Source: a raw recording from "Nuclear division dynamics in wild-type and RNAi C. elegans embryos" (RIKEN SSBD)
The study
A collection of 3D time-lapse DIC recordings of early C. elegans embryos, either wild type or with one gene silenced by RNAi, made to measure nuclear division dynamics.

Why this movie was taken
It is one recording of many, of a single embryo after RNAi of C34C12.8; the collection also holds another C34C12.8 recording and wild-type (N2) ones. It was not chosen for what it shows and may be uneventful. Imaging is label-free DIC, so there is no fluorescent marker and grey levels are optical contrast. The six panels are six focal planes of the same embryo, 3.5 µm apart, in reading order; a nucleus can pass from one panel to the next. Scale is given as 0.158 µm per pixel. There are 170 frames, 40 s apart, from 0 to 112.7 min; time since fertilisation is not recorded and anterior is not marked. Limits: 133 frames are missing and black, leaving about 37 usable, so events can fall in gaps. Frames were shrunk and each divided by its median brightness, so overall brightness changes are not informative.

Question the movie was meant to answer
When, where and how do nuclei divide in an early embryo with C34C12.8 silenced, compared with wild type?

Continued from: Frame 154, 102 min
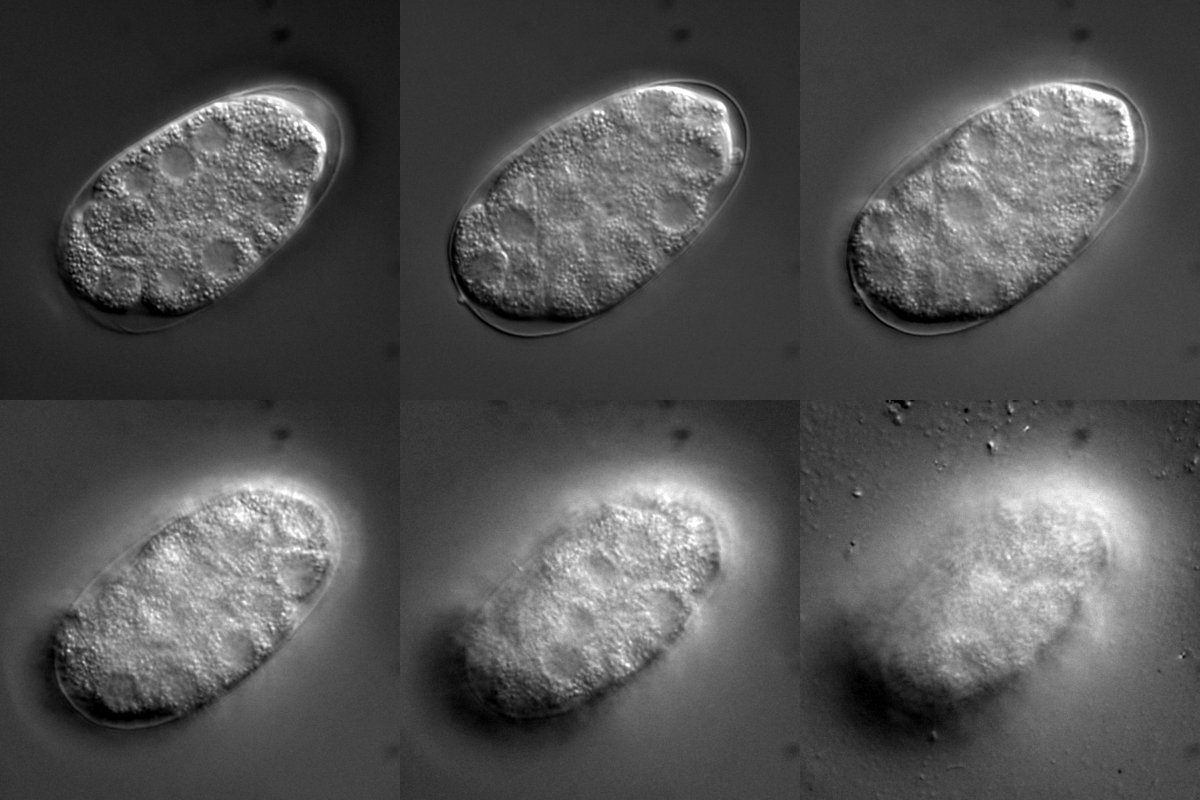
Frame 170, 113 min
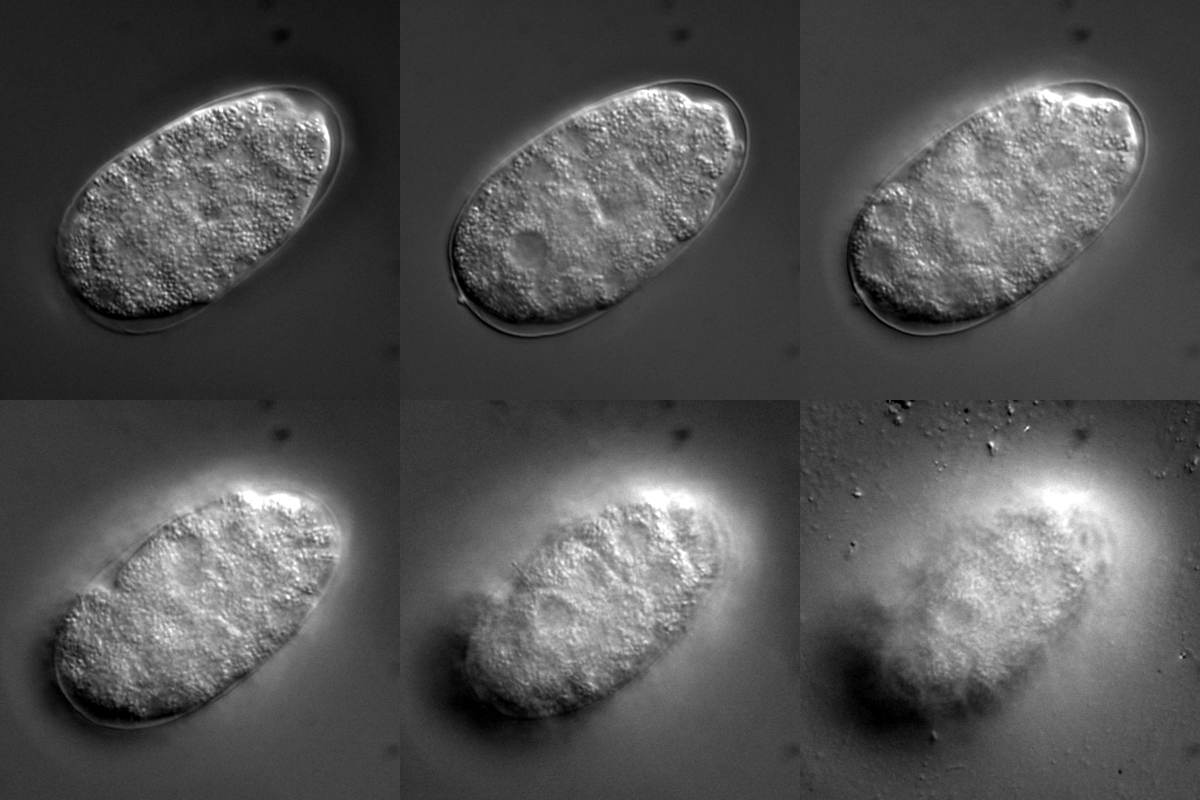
Many outer cells, probably including AB descendants, have entered or just completed another mitosis. Most crisp nuclei that lined both flanks at 102 and 103 min were still visible at 109 min, some enlarged and softer-edged, but are gone by 113 min, leaving granule-filled cytoplasm and a few vague clear areas. Their widespread loss within about 4 minutes suggests loosely synchronous envelope breakdown rather than scattered changes in depth, but no spindles or sister pairs are visible. This comes about 30 min after the previous AB wave, somewhat longer than the roughly 25 min in two wild-type recordings of this collection.

Other cells stay in interphase. One round, smooth-edged nucleus toward the posterior end and another in the interior can be followed at 102, 103, 109 and 113 min, keeping their places and outlines. They therefore probably did not divide while the outer cells did, as expected of slower-cycling E or germline descendants, though their lineage is inferred.

The posterior end has smoothed, and its strongly curved membrane has disappeared, consistent with relaxing tension. A flank notch in a deeper plane, a new central border and ragged clefts at the opposite end show that shape changes continue elsewhere. Gastrulation remains unproven. The recording ends without evidence of general arrest.

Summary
The embryo partitions one large, yolk-filled zygote into smaller cells without growing. Dynein and microtubules position nuclei and spindles, actomyosin constricts the cell, and PAR polarity normally makes some divisions unequal. At 0 min two separate, intact nuclei lay in a deeply notched cell, probably a zygote in pseudocleavage. By 6 min the notches had relaxed and a single blurred central clear area suggested that the pronuclei had met. Two unequal cells, probably AB and P1, were present by 14 min. AB rounded and neared mitosis by 19 min, and four cells in a diamond were present by 35 min. By 47 min ABa had two daughter nuclei and a furrow was dividing EMS; P2 divided unequally only at about 51 min. AB nuclei then broke down and re-formed nearly together near 58–63 and 79–84 min. Between these rounds the presumed E and MS cells divided by about 70 min and C by about 75 min. By 102 min many small cells filled the shell, and by 113 min most outer nuclei had been lost to another mitosis while two inner ones stayed intact.

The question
The movie answers this partly. Nuclei kept dividing, usually leaving one per cell where boundaries could be traced, in the order AB daughters, EMS, P2, next AB round, E and MS, C, next AB round. The clearest evidence is the unequal pair at 14 min, the diamond at 35 min, ABa's daughters and the EMS furrow at 47 min while P2 remained in interphase, and P2's partition at 50–53 min. Spindles and chromosomes were not resolved, AB and P1 divided in a gap, and later lineages are inferred from position and timing. The order looks normal, with no arrest. From one AB envelope breakdown to the next took about 21 min and then about 30 min, against about 15–18 and 25 min in two wild-type recordings of this collection. This could be a mild slowing, but one sparse recording without known temperature cannot assign it to the RNAi or confirm the knockdown.

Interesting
1. The starting cell is deeply and obliquely notched, with a lobe in deeper planes. This could be strong pseudocleavage contractility, or a failed cytokinesis that regressed. A wild-type recording and the other C34C12.8 recording also form deep furrows that relax as the pronuclei meet, so I favour pseudocleavage with fairly high confidence. Filming from meiosis with labelled myosin and membrane, in RNAi and control embryos, would measure whether it is unusually strong.

2. Cells round and press into neighbours around division: AB by 17–19 min, P2 at 50 min, and probably MS at 66 min. For AB in wild type, higher actomyosin tension explains this bulge [PMC3254656]; mitotic tension in later cells could likewise help arrange the embryo. Confidence is good for the rounding and low for its later role. Labelled myosin, with laser cuts of the cortex or acute myosin inhibition, would test this.

3. Distinct nuclei are smaller at 113 min than at 35 min, roughly 4.5–5 against 7–8 µm wide, suggesting that nuclear size follows cell size or the supply of imported components. Confidence is moderate, because cycle phase and focal plane also alter apparent size. Volumes of labelled nuclei and cells, compared just before envelope breakdown, would test it.

